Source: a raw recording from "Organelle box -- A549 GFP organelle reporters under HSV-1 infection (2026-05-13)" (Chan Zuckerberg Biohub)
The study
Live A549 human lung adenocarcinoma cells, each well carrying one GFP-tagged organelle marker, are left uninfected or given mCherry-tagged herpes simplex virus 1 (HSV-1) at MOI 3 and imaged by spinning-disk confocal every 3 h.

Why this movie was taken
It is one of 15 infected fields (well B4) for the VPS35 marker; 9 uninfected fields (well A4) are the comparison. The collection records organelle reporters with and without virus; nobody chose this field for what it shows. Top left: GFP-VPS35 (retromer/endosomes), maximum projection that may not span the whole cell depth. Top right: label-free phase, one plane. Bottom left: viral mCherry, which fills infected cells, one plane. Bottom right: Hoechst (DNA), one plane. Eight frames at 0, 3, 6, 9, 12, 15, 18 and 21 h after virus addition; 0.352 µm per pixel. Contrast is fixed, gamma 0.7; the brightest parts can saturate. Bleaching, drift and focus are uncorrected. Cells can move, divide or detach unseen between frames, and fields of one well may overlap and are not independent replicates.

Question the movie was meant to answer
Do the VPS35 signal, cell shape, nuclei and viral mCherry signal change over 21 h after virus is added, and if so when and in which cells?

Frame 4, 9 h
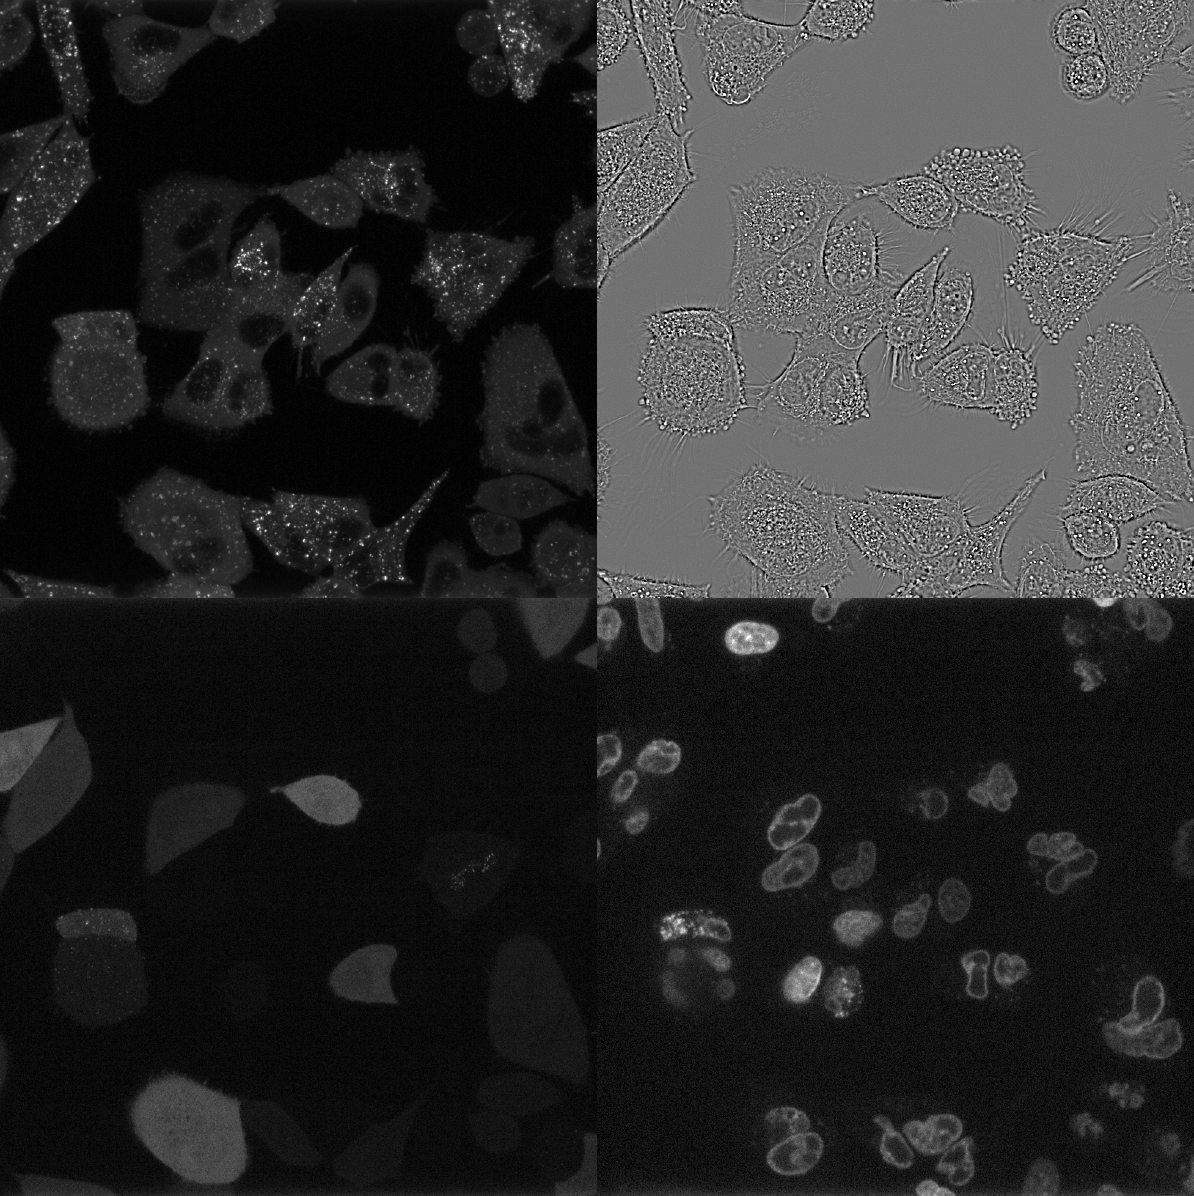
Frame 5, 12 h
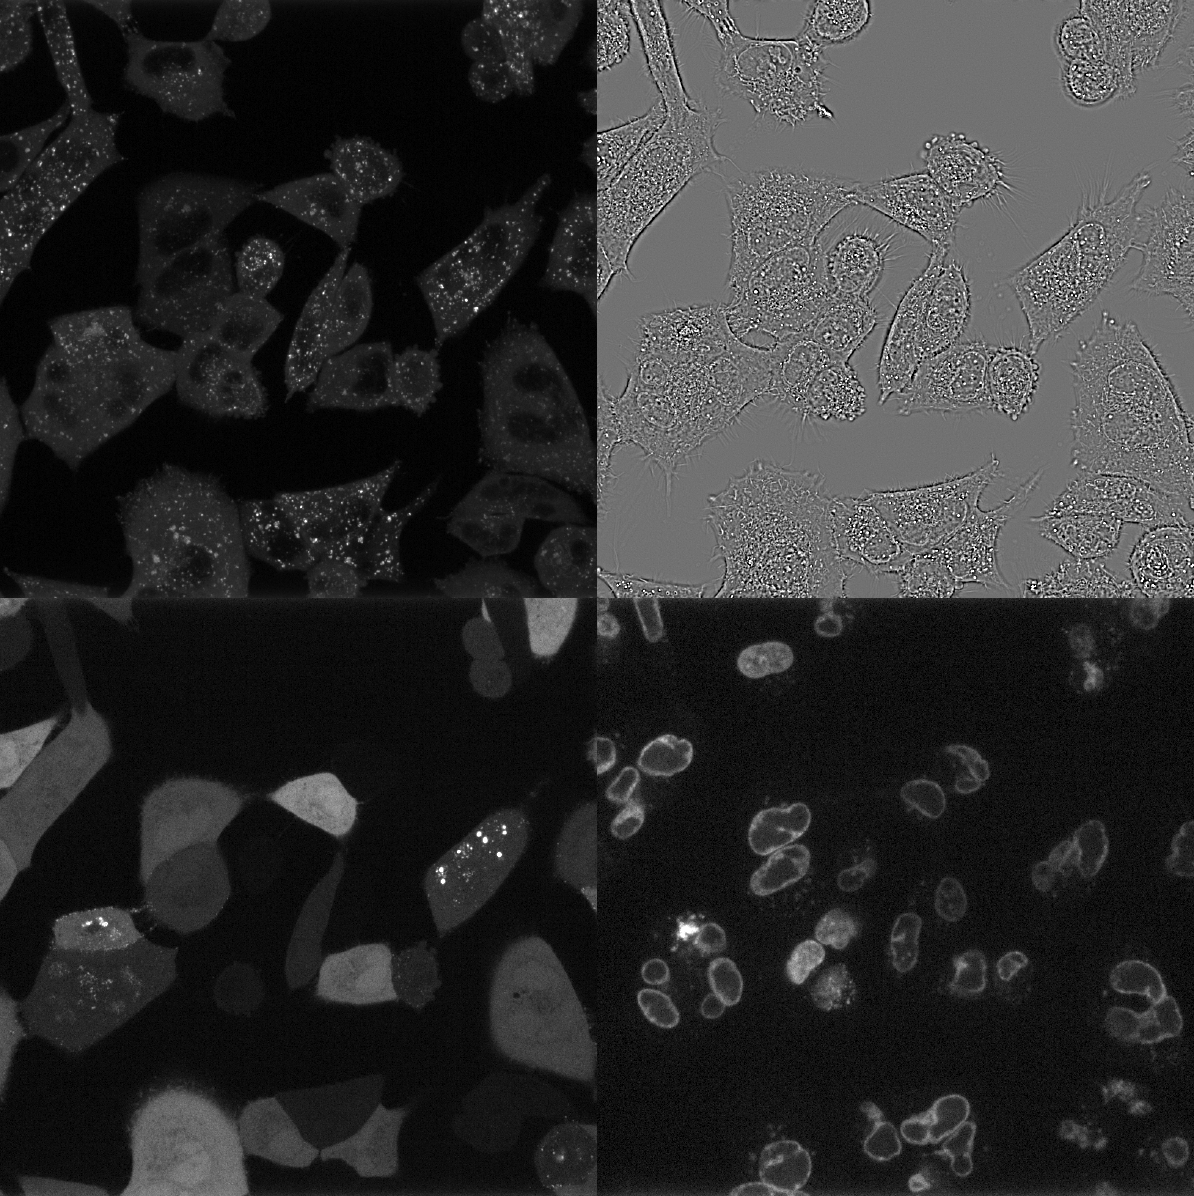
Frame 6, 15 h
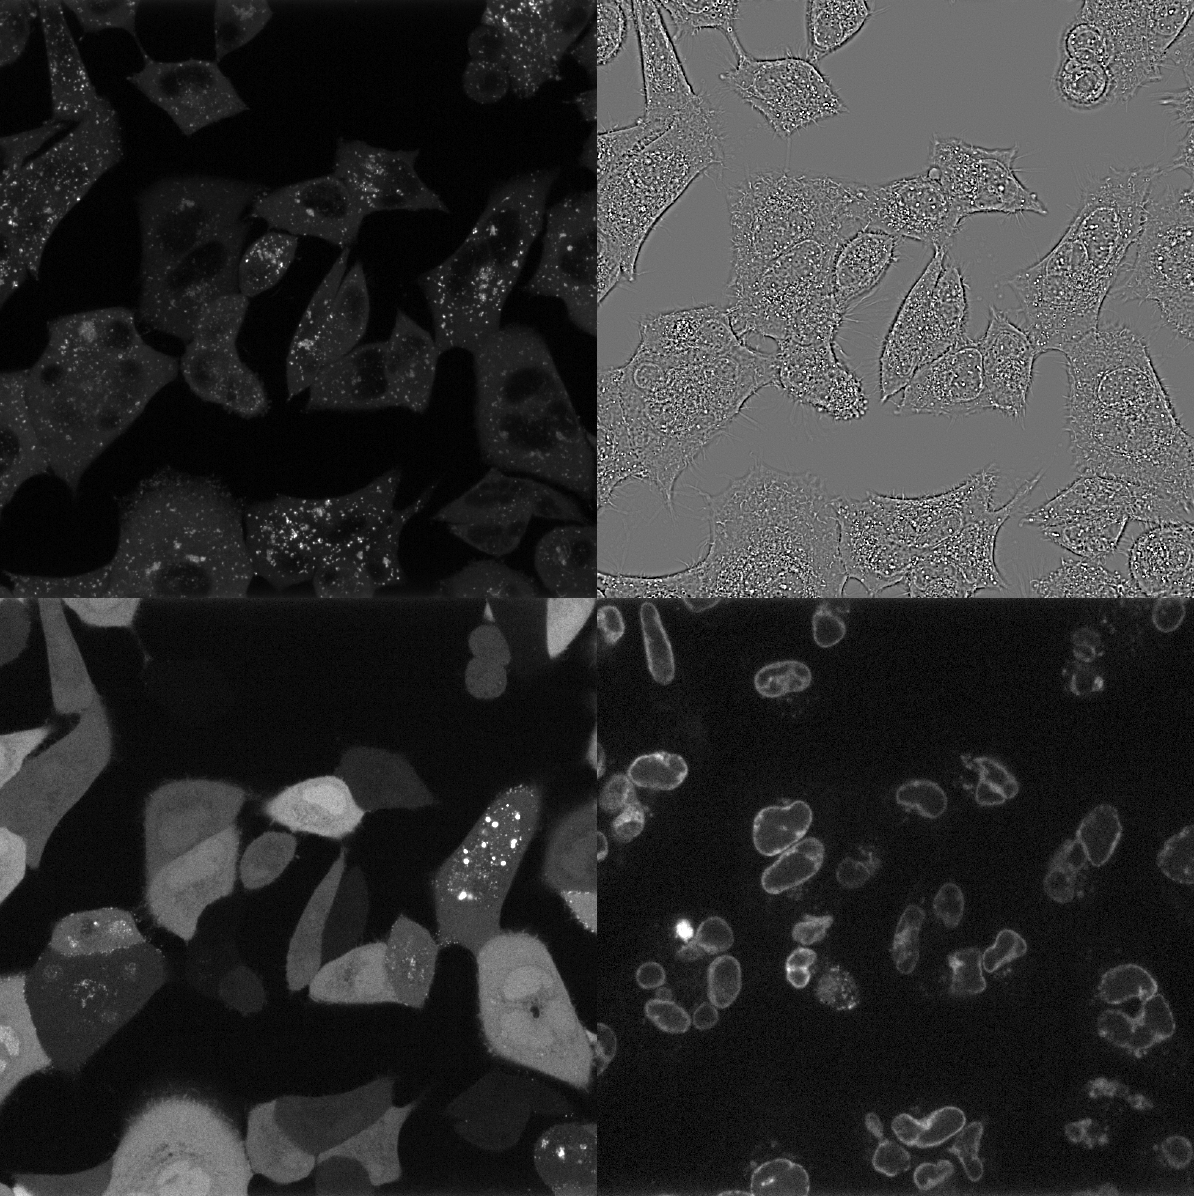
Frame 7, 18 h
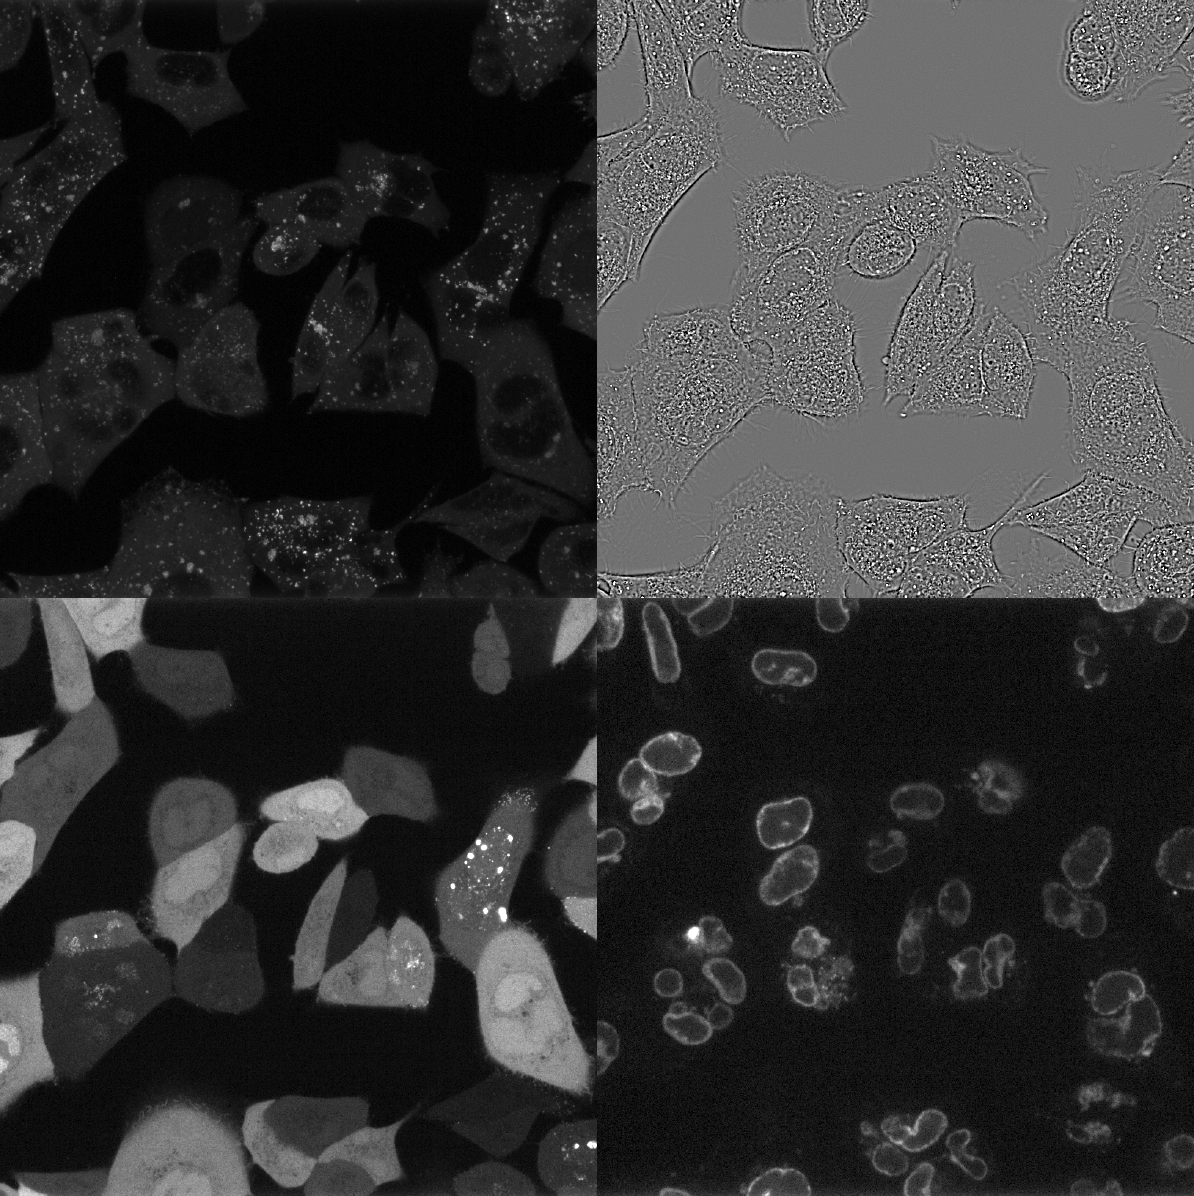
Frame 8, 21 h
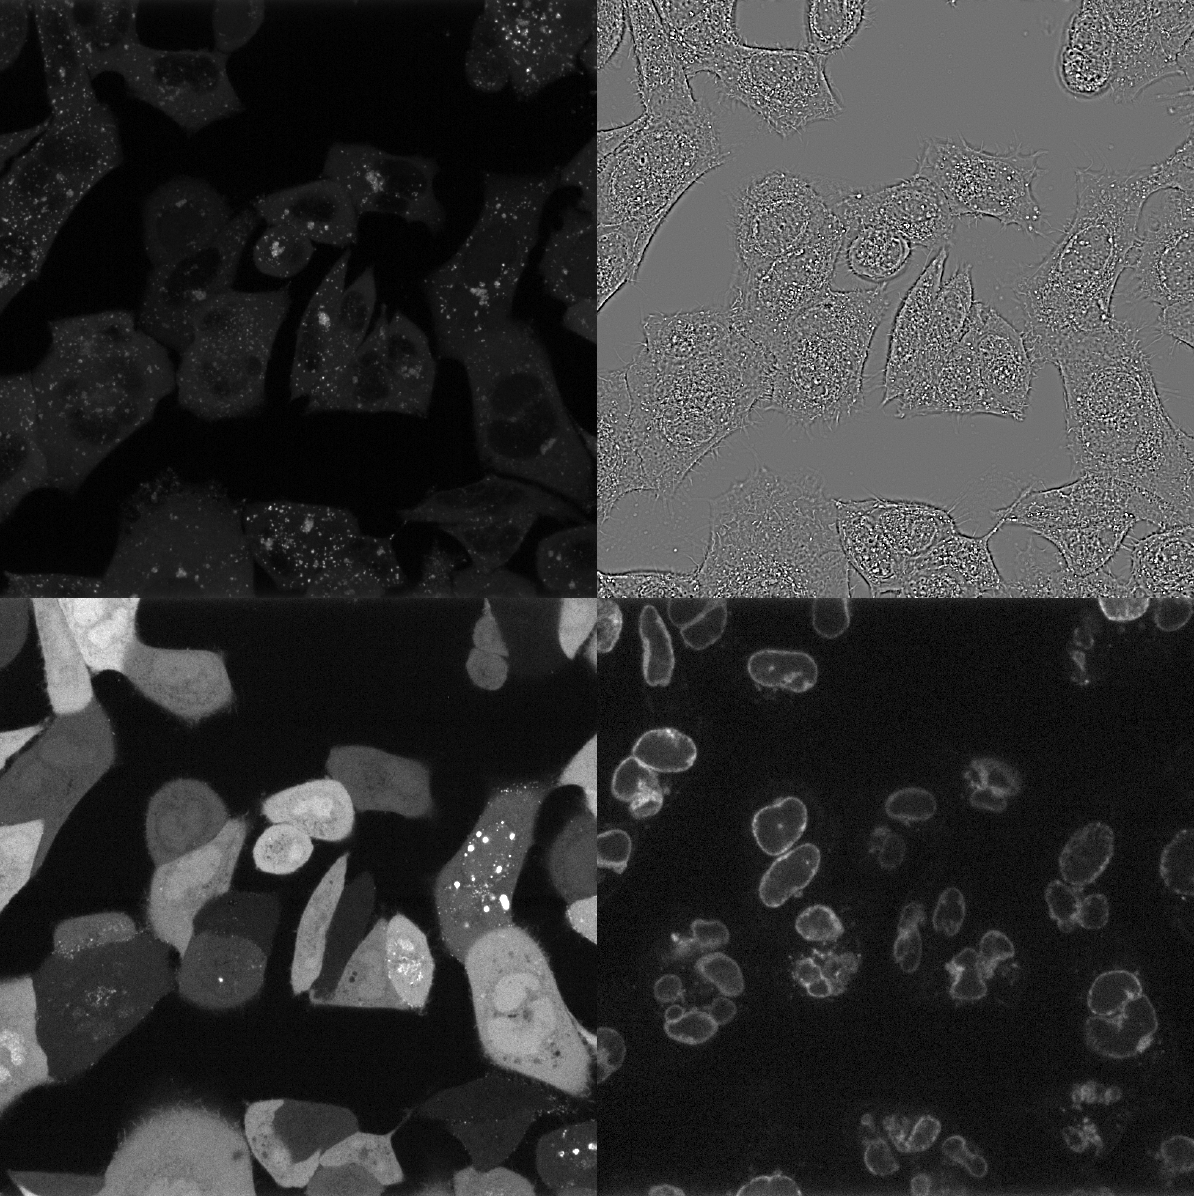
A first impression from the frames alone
MCherry collects into large, persistent globules in one cell, and the specks appear before most of its diffuse signal. Seen: this cell has mCherry specks beside its nuclei at 9 h while its diffuse signal is low. By 12 h they are a row of large globules, they multiply by 15 h and persist to 21 h, while brighter neighbours stay mostly smooth. The globules do not match the VPS35 clusters. Established: mCherry is fairly resistant to acid and proteases and can remain fluorescent in lysosomes. Inference: a soluble reporter that only aggregated at high dose should form globules in the brightest cells, so level alone does not explain this. The cell may be sending viral protein or cytoplasm to lysosomes (autophagy), may have engulfed debris from an infected cell, or may hold reporter-containing inclusions. If it is autophagic, it would mark an unusual cell-level response to infection.

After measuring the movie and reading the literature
Viral red protein forms balls inside some nuclei
In some herpes-infected cells the red virus-encoded protein gathers into bright round bodies about 1–2 micrometres wide, mostly lying within the outline of the cell nucleus, which fits known clumps of viral protein better than waste in lysosomes.

The tests that would name these bodies cannot be run: the tagged protein is not stated, and there is no capsid, chaperone or lysosome stain, mCherry stack or second infected well. What follows is about position, timing and frequency.

The first reader saw red globules in one HSV-1-infected cell and suspected lysosomes, autophagy or swallowed debris. The globules are real but lie within the nuclear outline. In that cell 86–100% of spot pixels are nuclear at every time from 9 to 21 h, though nuclei cover 42–50% of it; compact globules are nuclear in 50 of 51 detections over 12–21 h, the same bodies recurring. They do not meet VPS35 beyond chance. Fine specks also lie near the nuclei and at the cell edge; their nature is open.

The timing claim holds: specks are visible when diffuse mCherry is 0.014, against 0.197 at 21 h.

The cell is not unique. Foci appear in 7/30, 18/68, 32/93, 25/86 and 27/84 measured mCherry-positive nuclei at 9–21 h in four fields of one well. Two uninfected fields give none. Taking groups of globules as a proxy for cells, 8/10, 15/19, 14/17 and 14/16 are mostly nuclear at 12–21 h. Against this, isolated spots are not clearly nuclear (8/23 at 21 h), and an unfiltered spot count showed little enrichment. The claim is therefore limited to large globules in clusters.

Whether globules follow reporter level is unresolved: relative threshold no, two absolute thresholds yes, a strict one no clear link.

Could the processing make them? Projection cannot: mCherry and Hoechst are single planes, assumed equal. Fixed contrast and saturation may enlarge globules, not create them, since controls on the same scale show none. A single plane could misplace a body in a nuclear fold.

My reading (about 60%, inference) is a nuclear aggregate of a tagged viral protein. The nearest paper opened, PMC3432071, reports such bodies in a fraction of cells at comparable times with VP26 fusions and likens them to assemblons; PMC5977239 calls them a persistent challenge. Against it, most cells are filled smoothly, as by free mCherry, and no labelled input virus is seen. Free reporter in nuclear quality-control bodies is the chief rival; a mixed stock is untested.

What is left as new is small: a live sequence in A549 cells. It is mainly a caution that this mCherry is not a uniform fill. The construct sequence, then VP5 or Hsc70 staining, would decide.

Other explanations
1. Free mCherry, or a cleaved/misfolded fraction, held in nuclear quality-control bodies (VICE-like) or other nuclear inclusions. For: misfolded GFP170* enters such domains in HSV-1 nuclei; the reporter otherwise fills cells. Against: VICE domains form at 2–3 h at MOI 10, earlier than these foci. About 22%. Not testable here.
2. Mixed viral genotypes or co-infection (structural fusion in some genomes, soluble mCherry in others) as the main cause of smooth beside globular neighbours. For: some tagged constructs are reported to change (revert to non-fluorescent). Not testable here. About 10%; it can coexist with the main reading.
3. Autophagy/lysosomes or engulfed debris (the first reader's inference). Against, in the target cell: nuclear position and no VPS35 overlap above chance. VPS35 is not a lysosome marker, so the position is the stronger evidence. About 4% for the large globules; open for the cytoplasmic specks, such as those between the nuclei of the multinucleate cell at left.
4. Bodies in nuclear folds or just above/below the nucleus. mCherry and Hoechst are each one plane, assumed to be the same; some globules touch the rim and the nuclei are lobed. About 4%.
5. Autofluorescence, hot pixels or bleed-through. Against: none in two uninfected fields; Hoechst rims are not seen in mCherry. Under 1%.

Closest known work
NEAREST: PMC3432071 (opened by passages). VP26 fluorescent fusions of HSV-1 form intranuclear aggregates in a fraction of cells: with one GFP-VP26 strain 25% of nuclei at 6 h and 70% at 10 h; with the parent, first aggregates in a few cells by 12 h. They resemble 'assemblons', prominent at 16 h. Same: nuclear place, timing, subset of cells, fluorescent virus. Differs: scored by time point, known fusion, other cells; here the construct is unknown, cells are A549, and mCherry fills most cells smoothly. Left as new: only the live sequence, in the same A549 cell, of fine specks then large globules before most of the diffuse signal.
PMC5977239 (opened by passages): calls nuclear aggregates a persistent challenge of VP26 fusions, reduced but not eliminated by monomeric proteins; some constructs revert to non-fluorescent virus. Its own HSV-2 shows no aggregates.
PMC2752995 (opened by passages): misfolded GFP170* collects in nuclear VICE domains. Differs: transfected misfolded protein, 6 h, fixed.
PMC12716837 (opened by passages): eYFP-VP26/gM-mCherry HSV-1, nuclear and cytoplasmic capsid puncta; infected cells progress at different rates.
PMC12204162 (not opened; title and abstract opening only): HSV-1 nuclear aggregates sequester ribosome biogenesis factors.

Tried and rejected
- A general spot threshold over whole fields gave nuclear shares close to the nuclear area share (about 40%), except in field B_4_14 or B_4_3 at single times (folder other4 = B_4_3: 17/20 at 9 h). This went against nuclear enrichment; its detections probably include bright-cell borders (not checked one by one), so I added size, contrast and compactness filters. Even then enrichment is not significant at 9 and 12 h in B_4_2 or at 9 and 18 h in B_4_14, and isolated spots are not clearly nuclear.
- The automatic mask of the target cell failed at 18–21 h; a hand outline replaced it.
- The compact detector finds none at 9 h in the target cell, although fine specks are visible: they are too faint for it.
- Labelled input virions at 0–3 h: no difference from uninfected fields. Single virions may be below detection, so this does not exclude a virion tag.
- 'Globules are independent of expression level' was dropped because the answer changes with threshold.

